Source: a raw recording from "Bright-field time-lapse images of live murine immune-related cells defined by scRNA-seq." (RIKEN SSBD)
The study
The depositors filmed single live mouse cells, then isolated each with an automated cell picker and assigned its type by single-cell RNA sequencing. One set covers three cell lines (T cell, leukemia, hematopoietic progenitor); another covers primary blood CD4+ T, CD8+ T and B cells.

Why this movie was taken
It is one of many recordings in a collection pairing label-free movies with sequencing-defined cell types, and was not chosen for any event. It shows one cell of the leukemia line, imaged in a mixture of the three lines (inferred from the file name). Greyscale bright field, Nikon Ti2-E, 20x objective, one focal plane; brightness is optical contrast and depends on focus, not a reporter. 30 frames, 1 min apart, 0 to 29 min. The field is a 32 x 32 µm crop, enlarged 4x from 100 x 100 px (0.08 µm per pixel as shown), with fixed contrast and no frames dropped or averaged. The crop appears re-centred on the cell in each frame, so travel cannot be read. No treatment is recorded; medium, temperature and substrate are unknown.

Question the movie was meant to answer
What do the shape, outline and internal texture of this live cell look like over 29 min, and do they change?

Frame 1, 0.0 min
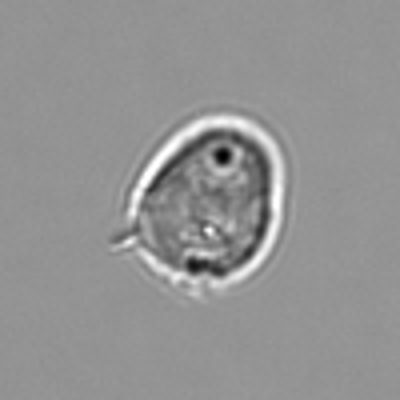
This is a single mouse leukemia cell, a transformed blood cell that carries its actin cortex just under the plasma membrane and packs a large nucleus into little cytoplasm. In such cells, myosin tension in the cortex tends to round the body, while local actin assembly or weakened membrane attachment pushes out protrusions or blebs. The recording probes how this balance, and the traffic of organelles inside, plays out over half an hour without treatment or labels; contrast comes only from refractive index and focus.

The cell now looks intact and mildly polarized. It is about 12 by 14 µm and ovoid, with a smooth, taut margin around most of its body and a continuous refractile edge that argues against gross lysis. One side is different: a thin process about 2 µm long leaves a corner, possibly a retraction fibre or filopodium, and the neighbouring membrane is ragged beside a cluster of dense bodies, suggesting local surface activity. At the opposite end sits a round inclusion of about 1.5 µm, probably a vacuole or lipid droplet, and a small refractile granule lies nearer the ragged side. The nuclear boundary cannot be resolved in the mottled interior. One frame cannot show whether this polarity reflects migration.

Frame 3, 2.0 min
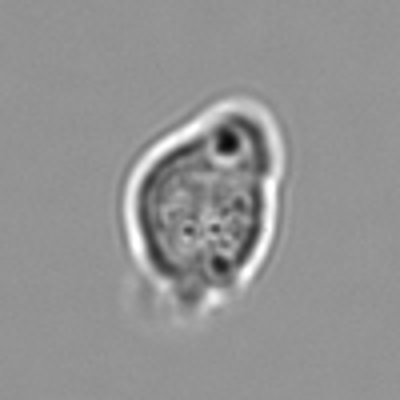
The cell crawls away from its inclusion-bearing pole while remodelling its cortex. Relative to faint fixed texture in the background, the body moves about 1.5 µm in the first minute and 5 µm in the second, toward its ragged side. That side is therefore the front, and the pole with the round inclusion the rear. At the front the thin process is lost by 1 min and a faint, blurred fringe reaches about 3 µm outward, probably membrane ruffles or a thin lamella partly out of focus. Migrating T cells likewise carry an actin-rich lamellipodium ahead and a uropod behind (PMC2808253).

The rear pole narrows into a blunt lobe by 1 min, with one flank turned inward. By 2 min that indentation is shallower and a small notch marks the opposite flank. The inclusion remains within the lobe, so this is not simply an organelle-free bleb; a uropod-like rear shaped by uneven actomyosin contraction is likelier. Inside, the dense cluster near the front no longer keeps its initial arrangement and small granules come into view, consistent with vesicle movement, though focus may contribute.

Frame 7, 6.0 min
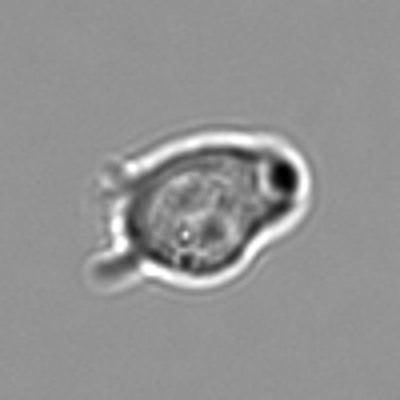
The cell creeps onward, tightens a neck behind its body and then turns. From 2 to 5 min it advances about 7 µm in its earlier direction, stalling from 3 to 4 min, as its ragged front frays less and the inclusion moves up against the rear cortex. By 5 min a neck indents both flanks and sets off a blunt rear lobe carrying the inclusion, while dense granules crowd the front beside a small frayed process. Actomyosin contraction behind the nucleus probably makes this neck, as in a uropod. By 6 min one flank has straightened and the other remains hollow, so the constriction eases rather than closing, which argues against cytokinesis.

A rounded, mottled domain stays ahead of the neck, probably the nucleus, too stiff and large to enter the lobe. Between 5 and 6 min the body shifts about 4.5 µm on a new heading and its long axis turns by about 35°, but the inclusion travels less than 2 µm. The front has thus swung around a nearly stationary rear. It now bears a stubby process 3–4 µm long and a smaller ragged one, probably competing protrusions.

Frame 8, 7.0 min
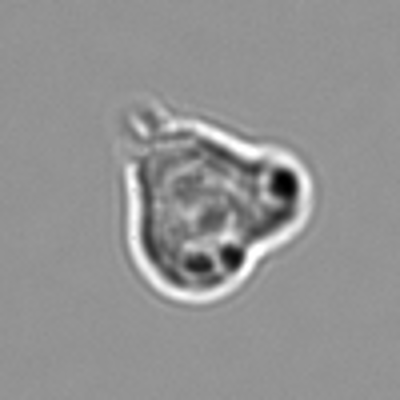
The cell gives up its two-ended form and spreads into three corners within a minute while still moving about 3.6 µm away from its inclusion-bearing rear. The body bulges sideways into a smooth, broad second lobe, separated from the rear lobe by a hollow, while the opposite flank flattens and dips. At the front, the stubby process is gone from its site and the ragged one now forms a forked, folded corner. Retraction of the stub is likeliest, although it could have swung into that corner. Competing regions of cortical contraction and softening probably redirect cytoplasm, so the rear is settled but the front is not.

Two dense bodies, each nearly 2 µm, now occupy the new lobe and resemble the polar inclusion, so they may be vacuoles or droplets of the same kind. Only one smaller dark body sat nearby before, and the bright granule is no longer visible; movement into focus is likelier than sudden growth, but fusion is possible. Two grey patches in the presumed nucleus, perhaps nucleoli, keep roughly the same arrangement, suggesting that cortex and cytoplasm deform around it.

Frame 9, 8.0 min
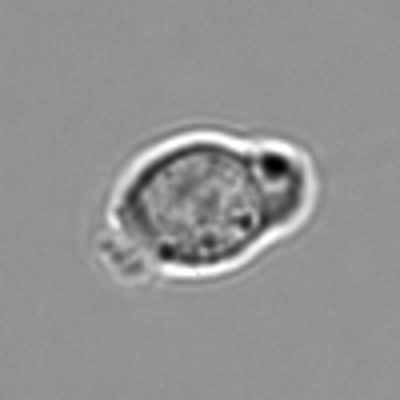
The cell abandons its three-cornered shape and runs about 6 µm, toward where the forked corner had been, returning to a two-ended form. The second lobe was thus a transient bulge rather than a lasting new front. It is drawn back into an ovoid body, while a shallow waist still sets off the inclusion-bearing lobe, which is dragged along behind. The cortex has probably regained tension over the bulge, pushing cytoplasm back toward the body. The forked corner is gone, probably spread or absorbed as the body advanced. A knobbly process of 3–4 µm now lies on the forward side, roughly opposite the lobe but some 60° off the path just taken. It may be a new protrusion, or the older one left to the side.

The rounded, mottled domain is more clearly bounded and ends in a curved edge at the waist, fitting a nucleus too large to enter the lobe. The two large bodies of the second lobe are no longer there; three smaller ones lie scattered along that flank. Vesicle movement or a roll through focus explains this better than fusion.

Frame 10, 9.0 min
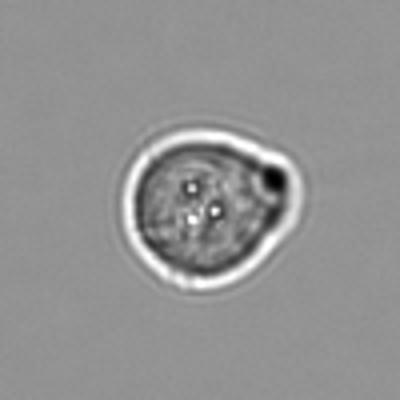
The cell rounds up by pulling in its rear while its front stands still. The inclusion-bearing end moves up about 3 µm and the front edge hardly advances, so the body shifts less than 2 µm. The lobe shortens to a low knob around the inclusion, and the waist almost disappears. At the front the knobbly process is gone, leaving a smooth, nearly circular margin with only a small kink on one flank. Myosin contraction at the rear, with tension spreading more evenly around the cortex, would return cytoplasm to the body in this way. A tilt that foreshortens the cell and hides the process above or below focus could also contribute. The inclusion stays against its polar cortex, so it still marks the rear.

The three dark bodies along the flank are no longer seen, and three bright spots lie near the cell centre. These are probably the same granules, with contrast reversed as they moved out of the focal plane, although they could be other vesicles. The nuclear edge is no longer distinct. The intact, refractile margin argues against lysis.

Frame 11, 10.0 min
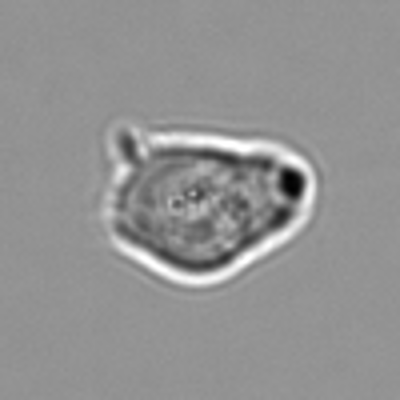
The cell breaks out of its rounded state by extending its front, so the rounding at 9 min was a pause. The front end reaches about 3 µm farther while the inclusion-bearing rear moves less than 1 µm, and the body lengthens by about 2.5 µm. It tapers toward the inclusion while one flank straightens and the other bulges to a blunt angle. Actin-driven extension at the front, with uneven actomyosin contraction along the flanks, probably does this. The front carries a stubby process, about 3 µm long, at one corner of a ragged, faintly outlined edge. It lies some 70° around the cell from the knobbly process of 8 min, so it is more likely a new protrusion than the old one coming back into view. The front–rear axis persists, but the site of protrusion does not.

The inclusion remains against its cortex. Of the three bright granules, only one weak bright spot remains, among small dark bodies, fitting vesicles shifting through focus. Faint curved lines beneath the cortex may trace the nuclear edge.

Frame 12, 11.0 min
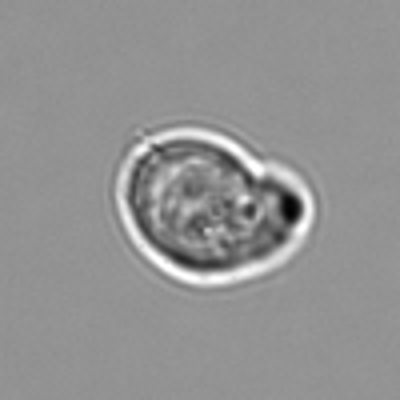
The cell draws in its front and rounds its main body, but this time keeps a distinct rear lobe, so cortical tension differs between the two ends. The front edge pulls back by 2–3 µm while the inclusion-bearing end stays almost in place, making this a brief reversal rather than rear retraction. The blunt flank and ragged far edge smooth into an ovoid body, while a sharp notch cuts one flank beside the lobe. The opposite flank stays convex, which suggests local contraction, or a fold where the lobe swells out past stiffer cortex, rather than a closed ring. The lobe's weaker refractile edge probably means it is thinner or lies at another height.

The stub is gone, leaving a kink and a faint wisp outside the membrane near its former base. It has probably retracted or folded out of focus.

Curved lines beneath the front cortex again suggest a nucleus filling the body. A dark body about 1 µm wide sits near the neck, probably a vesicle that moved or came into focus.

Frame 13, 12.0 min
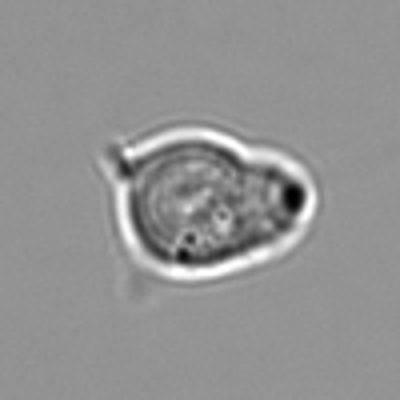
The cell sends its front out again and pulls its body forward from the rear, stretching the inclusion-bearing lobe. The front end reaches almost 4 µm farther and the rear follows by just over 1 µm. The lobe lengthens from roughly 4 to 5.5 µm and broadens, while the notch opens into a shallow hollow nearer the body, so the notch was a passing fold or contraction rather than a closing ring. Contraction around the body with a softer cortex at the lobe could also move cytoplasm into it.

A stubby process, about 2–3 µm long, again projects from the front close to the kink of a minute ago, so this site may have protruded twice. A faint, blurred veil lies beside the other front corner, probably a thin lamella out of focus. The front may thus hold two competing protrusions, and some apparent coming and going may be movement in height.

Smooth arcs bound the rounded body as far as the neck, consistent with a nucleus held ahead of it, though edge diffraction may add rings. Two dense bodies of about 1 µm now sit by one flank and the dark body near the neck is less distinct; vesicles have probably moved or changed focus.

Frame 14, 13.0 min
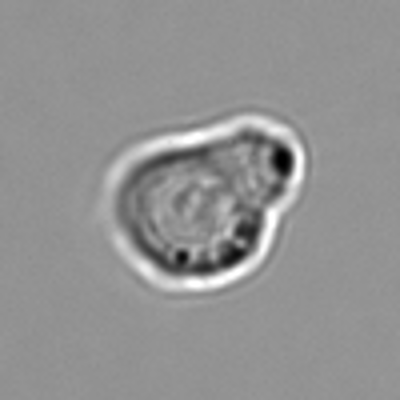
The cell makes its longest move so far, about 9 µm in one minute, toward the corner that had carried the faint veil. The veil was therefore probably a lamella that set the new heading, while the stubby process at the other front corner lost out and is gone. Front and rear travel nearly equally, 7–8 µm each. The long axis turns by about 30° and the inclusion-bearing lobe swings 25–30° toward one flank, so that the rear trails the new course. One flank's hollow flattens while a sharp notch cuts the other, which suggests bending at the neck as well as a pivot of the whole cell. The leading edge is now smooth with a faint haze outside it, as a thin or out-of-focus front would give.

Beyond the notch, the body cortex bulges and dense material gathers beneath it in two or three merged patches, each about 1.5–2 µm. Vesicles or droplets have probably been pushed into the cytoplasm between nucleus and cortex, or rolled into focus. The pairing of bulge and dense bodies resembles 7 min, supporting movement of existing organelles over sudden growth. Curved lines still outline a rounded, presumably nuclear domain ahead of the neck.

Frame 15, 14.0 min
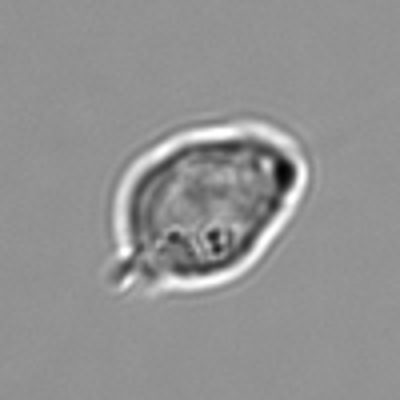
The cell advances another 5 µm, releases the bend at its neck and draws the inclusion-bearing lobe back into one lemon-shaped body. The notch is gone and that flank now runs almost straight, so the contraction or fold there was again temporary. The inclusion stays against its tapered cortex, marking the rear.

At the front, roughly opposite it, a ragged, split process about 2–3 µm long breaks an edge that was smooth a minute ago. It lies close to the line of travel, as a leading protrusion would. A distinct process has now been seen at 8, 10, 12 and 14 min but not at 9, 11 or 13, and not always at the same place. Cycles of protrusion and retraction could produce this, but so could a thin front rocking in and out of focus; one-minute sampling cannot give the true rhythm. Its absence at 13 min, when the cell had just moved fastest, shows that a visible process is not needed for advance.

The merged dense patches leave the cortex, and two or three smaller bodies lie 1–2 µm farther inside. Vesicles probably spread as the bulge relaxed, though a partial roll would also explain this.

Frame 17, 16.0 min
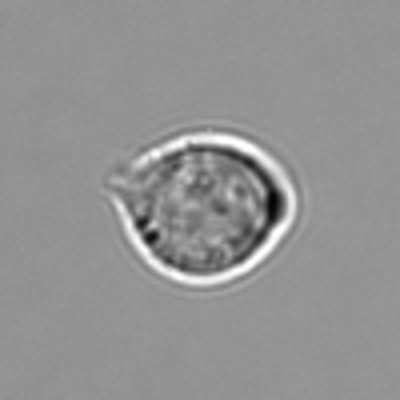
The cell stops and recoils, gathering almost all its contents into one round body with a pointed front. It barely moves by 15 min, when one flank is hollow beside the inclusion and the front process is gone except for a kink. A smooth curved edge separates the presumed nucleus from granular cytoplasm crowded toward the front. By 16 min the front has pulled back about 4 µm while the rear shifts less than 1 µm, and the hollow and lobe have nearly flattened, probably through more even cortical tension. The front tapers to a faint, ragged tip, perhaps membrane still attached to the substrate as the body recoiled. Two dense bodies lie along the cortex near its base.

Inclusion and tip both shift around the cell in the same direction, but the tip moves farther (roughly 70° against 20°). A whole-cell pivot alone is therefore insufficient; the tip has probably bent or formed anew.

The inclusion now appears as a crescent merging with the dark rim. It may be squeezed between nucleus and cortex, but its changing form makes the earlier vacuole or droplet reading less certain: it could partly be lensing by the curved pole.

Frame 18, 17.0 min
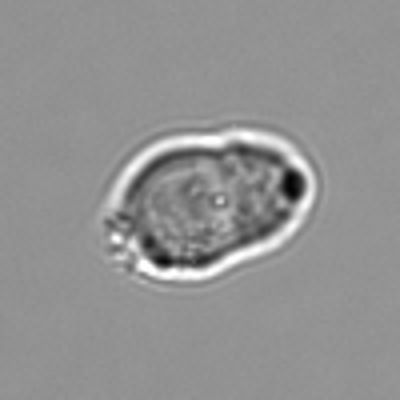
The cell restarts from its rounded state by extending its front again. The front end moves out about 3 µm while the rear follows by less than 1 µm, so the body lengthens by 2–3 µm and narrows only slightly, from about 12 to 11.5 µm. A kink on one flank and a shallow hollow on the other set off a broad rear lobe behind the nucleus; a contractile actomyosin waist probably shapes it. Coarse, granular material fills the lobe, while a finer-textured domain, probably the nucleus, sits toward the front. A bright, dark-ringed granule lies near their boundary.

The inclusion separates from the rim as a compact oval, which again favours a real vacuole or droplet, though lensing at the pole may still enlarge it.

The pointed front becomes a ragged cluster of knobs, probably ruffled membrane or small blebs at a protruding edge. The paired dense bodies remain by its base. Inclusion, dense pair and process all shift the same way around the cell, the process farthest, fitting a modest pivot plus re-formation of the front.

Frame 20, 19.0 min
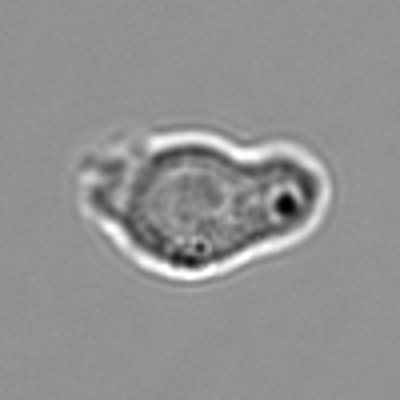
The cell runs about 11 µm in two minutes, nearly straight away from its inclusion, and spreads a thin, folded process ahead of it. At 18 min the body is about 12 µm across and tapers into a blurred front. By 19 min this has opened into a veil about 4 µm long, pointing along the path, so it is probably a lamella or ruffle, partly out of focus. At the rear, one flank is deeply hollowed and the other flattened beside the lobe. Over the last minute the front extends 7–8 µm and the rear only 4–5 µm, stretching the cell to about 20 µm, veil included. Actomyosin contraction at the neck probably helps push the nucleus and body forward.

The inclusion leaves the cortex by 18 min and lies free in the rear lobe, making lensing at the pole an unlikely main cause and supporting a real vacuole or droplet. A rounded domain with grey patches, probably the nucleus and nucleoli, stays ahead of the neck, with granular cytoplasm in the lobe behind it.

Dense bodies now sit along mid-flank rather than beside the front. If they are the same vesicles, they lagged as the front moved on, so they are not fixed to the protrusion.

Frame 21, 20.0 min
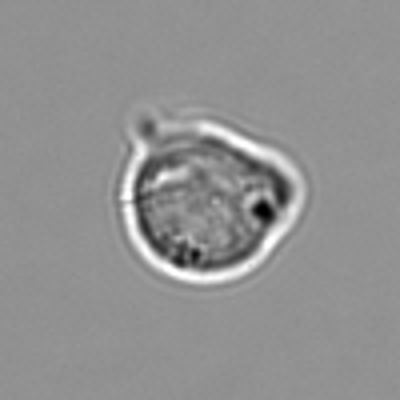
The cell pulls up its rear and gathers into one broad body, as in the rounding at 9 min. The rear edge advances 5–6 µm while the front moves less than 1 µm, so the cell shortens from about 20 to 15 µm, veil included, and widens from roughly 12 to 13 µm. The lobe becomes a blunt corner with the inclusion close beneath its cortex. Myosin contraction in the rear, followed by relaxation of the neck, would return cytoplasm to the body; a tilt could add to the shortening.

At the front the spread veil is gone and a knob about 2 µm across projects nearby, some 35° around the cell. The inclusion and dense bodies turn much less, so the front probably withdrew its veil and protruded again beside it, rather than the whole cell pivoting. A new bright streak and a fine dark line meeting the margin near the veil's former base may be membrane folded against the body.

The dense bodies stay grouped along the same flank, away from the knob. The nuclear edge is no longer distinct.

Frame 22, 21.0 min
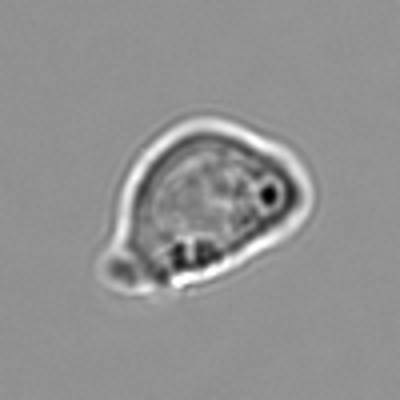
The cell re-extends from its round form, drawing in one knob and putting out a similar one about 90° around the front half of the body. It returns to a two-ended form roughly 18 µm long, chiefly because the front reaches about 3 µm farther while the rear stays put; the body itself shifts only about 1 µm. The inclusion and dense bodies turn only about 10–15° the same way, so a whole-cell pivot cannot explain the knob's move. Either one protrusion retracted and another formed, or a flexible one swept beneath or over the body between frames. There is thus no single fixed site for protrusion. The new knob is 2–3 µm wide and joined by a pinched base, as a bleb or a folded lamella partly out of focus would be.

The flank between knob and inclusion flattens, probably under actomyosin tension, while the other stays convex. Along the flattened side the dense bodies fill out into two clumps, with a smaller one at the knob's base; vesicles have probably gathered or come into focus there. An oval, fine-textured domain, probably the nucleus, is distinct again, with granular cytoplasm between it and the now rounder inclusion.

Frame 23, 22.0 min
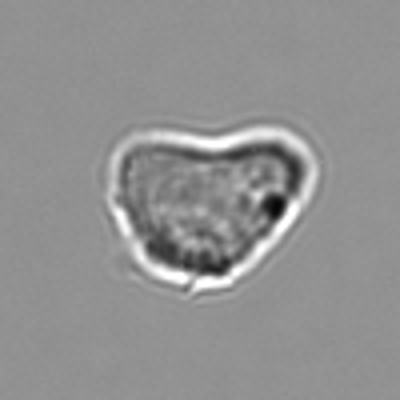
The cell turns and travels about 7 µm in a minute toward the flank that had been flattened, reversing its curvature as it goes. That flank now bulges as the leading side, and the formerly convex one caves in behind, giving a bean-shaped body. The heading bends by roughly 60–70° from the run before 20 min, toward the side where the knob had formed. Actin-driven protrusion on the bulging side, with actomyosin contraction along the hollowed flank, probably moves cytoplasm across the cell, although a partial roll could contribute. The knob is gone, leaving a smooth corner and a faint wisp outside it, so it was probably absorbed, retracted or folded beneath the body. A fine slit in the leading margin may be folded membrane, like the dark line at 20 min.

The dense clumps spread into a row roughly 6–7 µm long beneath the bulging cortex. Bulge and dense bodies were also paired at 7 and 13 min, which supports displacement of existing vesicles over new formation.

The inclusion moves from near the rear lobe's tip to the cortex on the bulging side and looks larger, probably from focus or merging with the dark rim. During this turn it no longer lies directly opposite the direction of travel. The nuclear edge is again indistinct.

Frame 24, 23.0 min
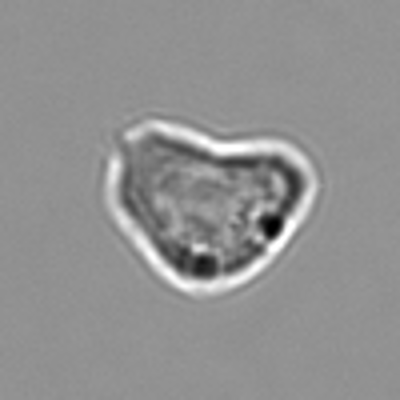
The cell halts and shifts back by nearly 2 µm, yet keeps the bend it made a minute ago, so this curvature is more than a momentary fold. The hollow stays about as deep, probably held by actomyosin tension along that flank, while the opposite side draws into a blunt corner. The resulting three-cornered outline recalls 7 min. The hollowed flank turns about 10° and the inclusion slides roughly 1.5 µm the same way, still against its cortex, fitting a small pivot plus some movement of the inclusion.

The slit and wisp are gone from the bulging side, and a new break interrupts the refractile rim at the corner farthest from the inclusion. Membrane folding or a process starting outside focus could cause it; with no visible loss of contents, rupture is unlikely.

Beneath the blunt corner, the row of dense bodies gives way to one rounded body about 2 µm wide, with smaller patches beside it. Its bright cap resembles the inclusion's bright fringe, suggesting a similar vacuole or droplet. Crowding or focus is likelier than fusion, though fusion remains possible.

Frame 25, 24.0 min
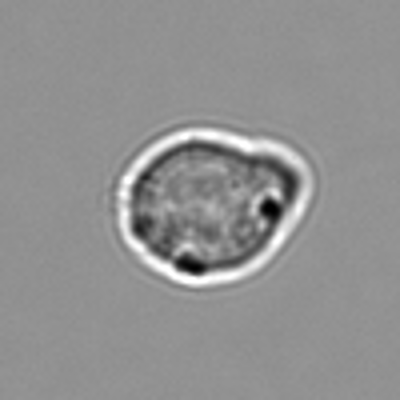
The cell stays almost in place and pulls its three corners back into one ovoid body, so the bend at 22–23 min was a short-lived deformation. It shifts only about 1 µm and shortens from about 16.5 to 15.5 µm, and the hollowed flank fills out until only a shallow kink remains beside a low lobe near the inclusion. More even actomyosin tension around the cortex probably returns cytoplasm to the hollow. As at 9, 11 and 16 min, the rounder form comes with little net travel.

The corner that carried the break in the rim is drawn in, and the margin there is continuous. This fits a membrane fold or process that was retracted or left focus, and further weakens rupture.

Beneath the former blunt corner, the rounded dense body becomes a darker, flattened patch against the cortex but keeps its bright cap. It may be squeezed there by the nucleus, although focus or merging with the dark rim could flatten it. The inclusion shifts about 1.5 µm toward the lobe, again moving independently of this body, while a dark patch appears under the far cortex, probably vesicles entering focus.

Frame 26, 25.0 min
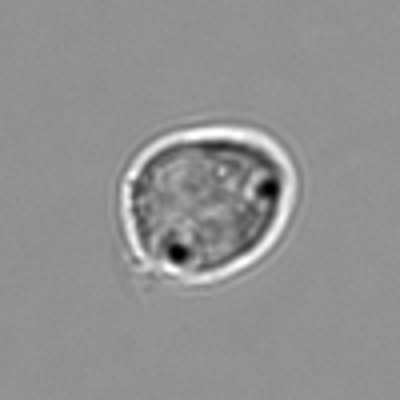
The cell remains nearly stationary, moving less than 1 µm, and finishes rounding its main body while a small, ragged process reappears. Cortical tension thus evens out over most of the surface but not at one site. The kink and low lobe smooth away, and the body shortens from about 15.5 to 14.5 µm, probably as actomyosin draws cytoplasm back from the lobe. Roughly opposite the inclusion, on the side that has usually led, the refractile rim is broken where faint, wispy membrane reaches about 2 µm outward. A weak new protrusion, retraction fibres of an earlier one, small blebs or a process partly out of focus would fit. The rim is otherwise continuous and the contents remain, so lysis is unlikely.

The flattened dense body rounds up to about 1.7 µm and separates from the cortex near the process, consistent with a deformable vacuole or droplet released from squeezing, although focus may contribute. It and the inclusion shift about 1–1.5 µm in opposite senses around the cell, so a pivot alone cannot explain their movement. A small bright granule comes into view near the lobe's former base, probably through focus.

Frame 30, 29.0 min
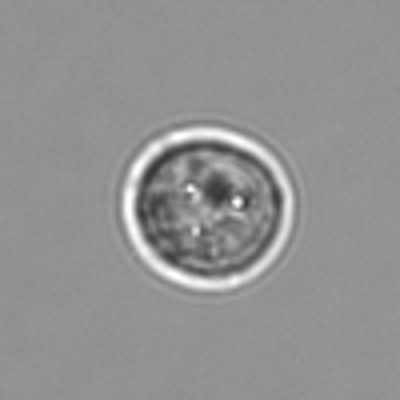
The cell withdraws its last process, rounds up and travels back the way it came, toward its former rear. It covers about 18 µm net in four minutes, 3–7 µm each minute. At 26 min a frayed process still breaks the rim, now at the trailing side, with three dense bodies at its base. By 27 min it is gone and the outline is a smooth circle about 12 µm across, widening to about 13 µm by 29 min. A reversal of polarity is possible, with a new front too thin or too high to see. Equally, the cell may have lost adhesion and be drifting or rolling; one focal plane cannot decide. Even actomyosin tension would explain the round shape in either case, and the later widening could be slight flattening, swelling or focus.

The inclusion, if it is the same body, moves from the cortex to within about 1.5 µm of the centre, growing broader and fainter, while bright granules keep changing their arrangement. Such inward drift with defocus suggests rolling or turning end-on, which could hide a protrusion. A small dark patch at the rim near its old place at 28–29 min leaves its identity uncertain. Rounding before mitosis is possible, but no condensed chromosomes are visible. The continuous rim and retained contents argue against lysis.

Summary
This mouse leukemia cell crawls as a polarized amoeboid cell for most of the movie, then rounds up and moves back. Faint fixed texture in the background reveals its travel: about 56 µm net by 25 min along an 82 µm path, averaging 3 µm/min with bursts of 7–9 µm/min (13 and 22 min). Almost every larger step leads away from the large inclusion. The ragged side with its changing processes and veils is therefore the front, and the inclusion-bearing lobe behind the presumed nucleus is the rear, probably a uropod. Advance is partly stepwise. The front reaches out while the rear stays (10, 17 and 21 min), or the rear is pulled up while the front stands still (9 and 20 min); sometimes the front recoils (11 and 16 min). Uneven actomyosin tension probably makes the neck behind the nucleus (5, 11, 13 and 19 min), without division. The cell is briefly three-cornered at 7 and 23 min. It nearly stops from 22 to 25 min. From 25 to 29 min it loses its process, becomes round and travels about 18 µm toward its former rear, by reversed migration or by drifting and rolling. The margin stays continuous apart from local breaks, mostly at processes, and contents are retained, so gross lysis is unlikely.

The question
The movie answers this largely. Shape and outline clearly change: the cell is ovoid with a thin process at 0 min, nearly round at 9, lemon-shaped with a split process at 14, two-ended with a knob at 21 and smooth and round at 29. These changes belong to locomotion, since longer shapes accompany larger steps and rounder ones pauses until 25 min. Internal texture also changes, as dense bodies gather along one flank at 21 min and bright granules with a faint, broad dark body appear at 29. Deformation and granule movement cannot be fully separated from rolling or focus in one plane, and the nucleus and myosin activity are only inferred. One cell cannot show what is typical; of three others of this line viewed, two had similar lobes and ragged fronts and one stayed round and in place.

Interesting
1. The inclusion usually trails until 25 min, despite repeated reshaping. In migrating T cells the microtubule-organizing centre lies behind the nucleus in the uropod (PMC2808253), and in dendritic cells lysosomes gather there (PMC8184920), so it could be a lysosome-related vacuole held at the rear, or a droplet passively excluded by the nucleus. Confidence is high for the pattern, low for identity. LysoTracker, BODIPY and a uropod marker would test it.

2. A faint veil at one front corner at 12 min lies in the direction of the 9 µm move that follows, while the stub at the other corner vanishes. Competing protrusions may choose the heading. Confidence is moderate for this one turn. Faster imaging with an actin reporter would test it.

3. The final rounding differs from earlier pauses because the round cell keeps moving, at about 5 µm/min. Loss of adhesion with rolling or flow, or reversed polarity, could explain this. Confidence in the cause is low. Z-stacks, longer filming, neighbouring cells as drift controls and a DNA dye would separate these and mitotic entry.

